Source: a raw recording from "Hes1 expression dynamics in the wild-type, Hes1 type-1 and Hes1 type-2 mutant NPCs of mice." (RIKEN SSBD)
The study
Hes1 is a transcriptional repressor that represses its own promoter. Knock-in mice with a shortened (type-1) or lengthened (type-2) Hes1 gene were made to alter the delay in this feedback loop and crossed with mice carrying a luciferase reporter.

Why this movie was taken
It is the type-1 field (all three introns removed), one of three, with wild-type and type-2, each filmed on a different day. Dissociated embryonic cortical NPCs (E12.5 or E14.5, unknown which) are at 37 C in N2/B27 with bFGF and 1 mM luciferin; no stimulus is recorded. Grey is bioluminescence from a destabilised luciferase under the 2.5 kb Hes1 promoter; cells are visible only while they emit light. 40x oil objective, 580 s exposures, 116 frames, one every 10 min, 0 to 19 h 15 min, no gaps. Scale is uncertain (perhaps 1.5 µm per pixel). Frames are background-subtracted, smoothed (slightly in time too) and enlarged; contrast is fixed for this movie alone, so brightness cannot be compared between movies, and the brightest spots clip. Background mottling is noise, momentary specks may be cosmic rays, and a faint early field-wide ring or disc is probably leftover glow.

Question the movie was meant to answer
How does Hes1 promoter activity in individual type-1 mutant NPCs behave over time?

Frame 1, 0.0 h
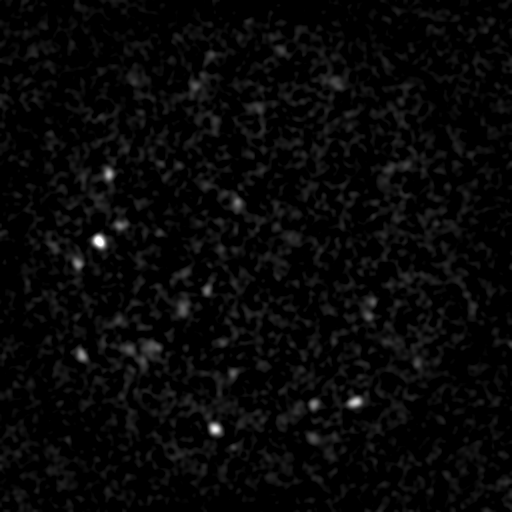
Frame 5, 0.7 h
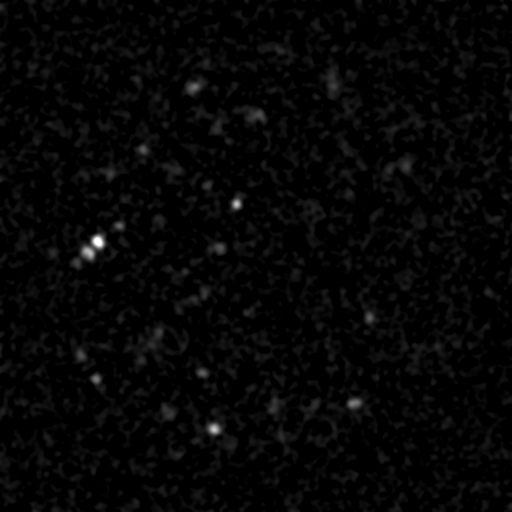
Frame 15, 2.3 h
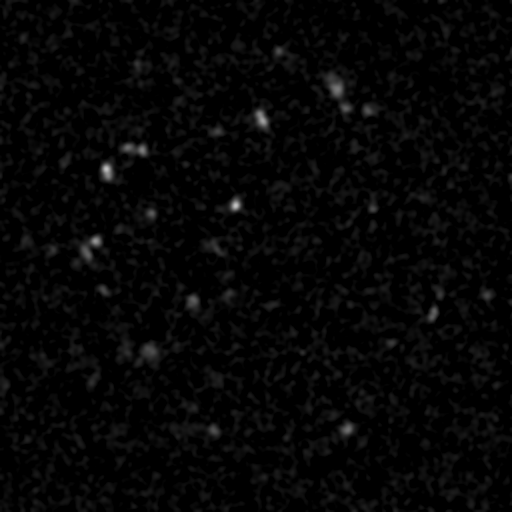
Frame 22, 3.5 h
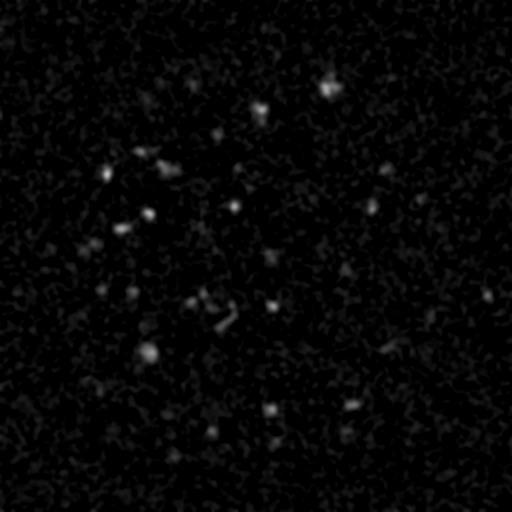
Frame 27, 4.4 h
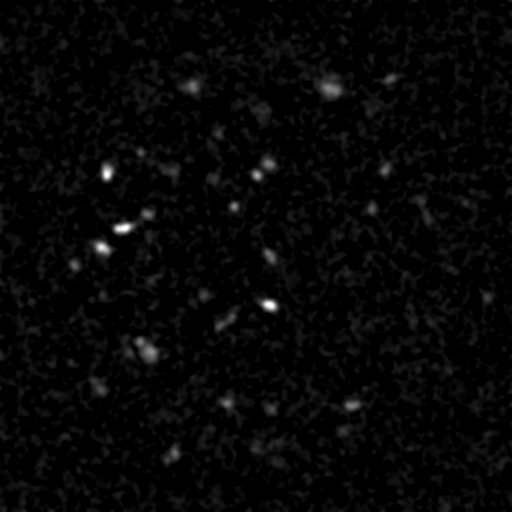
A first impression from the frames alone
One fixed site emits on and off for nearly the whole 19 h with shrinking peaks: a candidate damped single-cell trace. The notes score three maxima here (7.4, 9.5, 11.0 h). The contact sheets show light at nearly the same place much more often: faint at 0-0.7 h, back by 2.7 h, near clipping at 4.2-6.5 h, moderate through the three scored maxima, weaker around 12.6-13.7 h, and faint at 14.7, 15.9, 17.9 and 19.2 h. If this is one cell, it is the longest in-place record in the field. Its envelope falls from clipping to just above noise while it keeps reactivating. Theory predicts damping for a shortened delay (established knowledge). That this site is one cell and that it is damped is inference. A slow loss of Notch drive, flattening, or defocus would also lower the peaks.

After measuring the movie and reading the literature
One mutant brain progenitor glows, flickers, then fades
One spot, probably a single mutant brain progenitor cell, reports Hes1 activity for most or all of 19 hours, with one large burst followed by smaller uneven flickers, but this one trace cannot tell a damped rhythm from a burst followed by random fluctuation, and some cells in the other genotypes fade in the same way.

What could not be settled comes first. Whether this trace is damped depends on the baseline assumed, and whether damping belongs to the type-1 genotype is untested: one field per genotype, no unfiltered data and no transmitted light.

The observation holds for 1 of 1 sites. A spot at about x=120, y=229 exceeds corner noise in 116 of 116 frames and exceeds 1.5 counts in 89%, against a maximum of 66% among 400 random sites. It moves about 1 px per frame and is the only full-length track in this movie. Its shape, a body with a rightward extension, suggests one cell. Between 1.0 and 2.3 h, however, it is only at the 88th-92nd percentile of random in-field sites, so continuity is sure only from about 2.5 h.

The cell makes one large, display-clipping burst that collapses between 6.3 and 6.8 h. Smaller maxima follow at 7.3, 9.5, 11.0, 13.5, 16.5 and 18.3 h, 1.5-3.0 h apart. They decline overall but not in order. After 7 h the absolute swing shrinks with the mean, and relative swing falls only slightly (0.24, 0.22, 0.18).

Tests disagree. A stochastic oscillator is not preferred over aperiodic fluctuation in 3 of 3 windows with detrended nulls (p=0.07-0.92), though a weakly coherent rhythm would often be missed. A damped cosine from 5 h on beats linear drift (p=2/100) and is borderline against exponential decay (p=5/100), but adds nothing significant to a single step at 6.6 h (p=23/100), which was chosen after seeing the data. Its period jumps from 4.7 to 1.7-1.8 h with the baseline. After the burst alone, p=0.10. The simplest account is a burst that ends abruptly, then irregular activity on a falling mean.

Similar behaviour occurs elsewhere. Ring-down is preferred in 4 of 8 type-1, 4 of 16 wild-type and 4 of 29 type-2 tracks. Early-peaking sites end at a median 0.08 (n=8), 0.27 (n=4) and 0.12 (n=7) of peak, without a significant difference between genotypes. These lean toward type-1 but are coarse and selected.

Field-wide fading is unlikely, because field light is flat after about 8 h. Local defocus, lower Notch drive or a division near 6.5 h, when the body briefly rounds, remain possible.

The likely source, Ochi et al. 2020, was not readable. The nearest paper opened, a review citing it, says shortened Hes1 loses oscillation. What is left is one cell's trace, ordinary within that known picture.

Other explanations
1. Damped oscillation of the single-cell feedback: about 20%. For: ring-down beats linear drift, absolute swing shrinks. Against: no stable period, a single step does as well, nearly constant relative swing, dim interval before the largest peak. Attribution to the shortened gene is weaker still: ring-down is also preferred in 4 of 16 wild-type and 4 of 29 type-2 tracks.
2. Different cells sharing the site: about 10%, mainly a handover at 0.8-2.3 h, where light is not distinguishable from background. Against: smooth position afterwards.
3. Noise or cosmic rays only: under 2%, by persistence. Focus/flattening of this cell alone as the whole cause: about 3%; field-wide fading disfavoured by flat field light. Spot compactness falls from 3.4 to 2.7, so a local contribution is possible.
Contributor, not exclusive: division or a state change near 6.5 h, about 15%. For: axis ratio falls from 2.01 (6.0 h) to 1.48 (6.5 h) then light collapses. Against: no second daughter resolved, and clipping affects shape.

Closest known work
Nearest opened: PMC12546922 (passages): review; Hes1 gene length mutants reported to lose oscillation, citing Ochi et al. 2020; no trace of this cell.
PMC5444866 (passages): Gaussian-process test of oscillatory versus aperiodic Hes1-promoter luciferase in single C17.2 cells; same reporter kind and question; no intron deletion.
PMC5050025 (passages): stochastic Hes1/miR-9 model in which noise keeps fluctuations going where the deterministic system damps; no type-1 allele.
PMC4173035 (passages): Hes7 3'UTR knock-in damps oscillation and recounts damping on Hes7 intron loss; other gene and tissue.
PMC12084287 (passages): Hes1 population model with damped oscillations; theory.
PMC13286377 (passages): HES1/HES5 dynamics; cites Ochi et al.
PMC7581957: tried, not open.
Left as new: only this one cell's trace, with no established new behaviour.

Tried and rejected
Misplaced crop at y=262 instead of 227 (contact-sheet title offset ignored): site values in checks discarded. First GP null (p about 0-0.05) was not detrended like the data, so biased toward oscillation; replaced by checks. The 0.6-frame-smoothed null is smoother than the data, so less-smoothed nulls were added (p=0.07-0.19). In a check, 3 of 12 type-1, 1 of 12 wild-type and 1 of 12 type-2 tracks reached p<=0.05 for oscillation (20 simulations each); this leans toward type-1, though this site itself was p=0.95, and is too coarse to compare genotypes. The frame-31 ring-down includes clipped frames. Global fading rejected. Cannot be run here: unfiltered counts, transmitted light for cell identity or division, replicate fields per genotype.
Processing: smoothing (0.6 frame) can round noise into small bumps; clipping flattens the 4-6.5 h burst and could hide peaks inside it; per-frame background subtraction could shift faint values. None could create the burst or the persistence. The site was picked for its long, repeated emission, a selection effect.

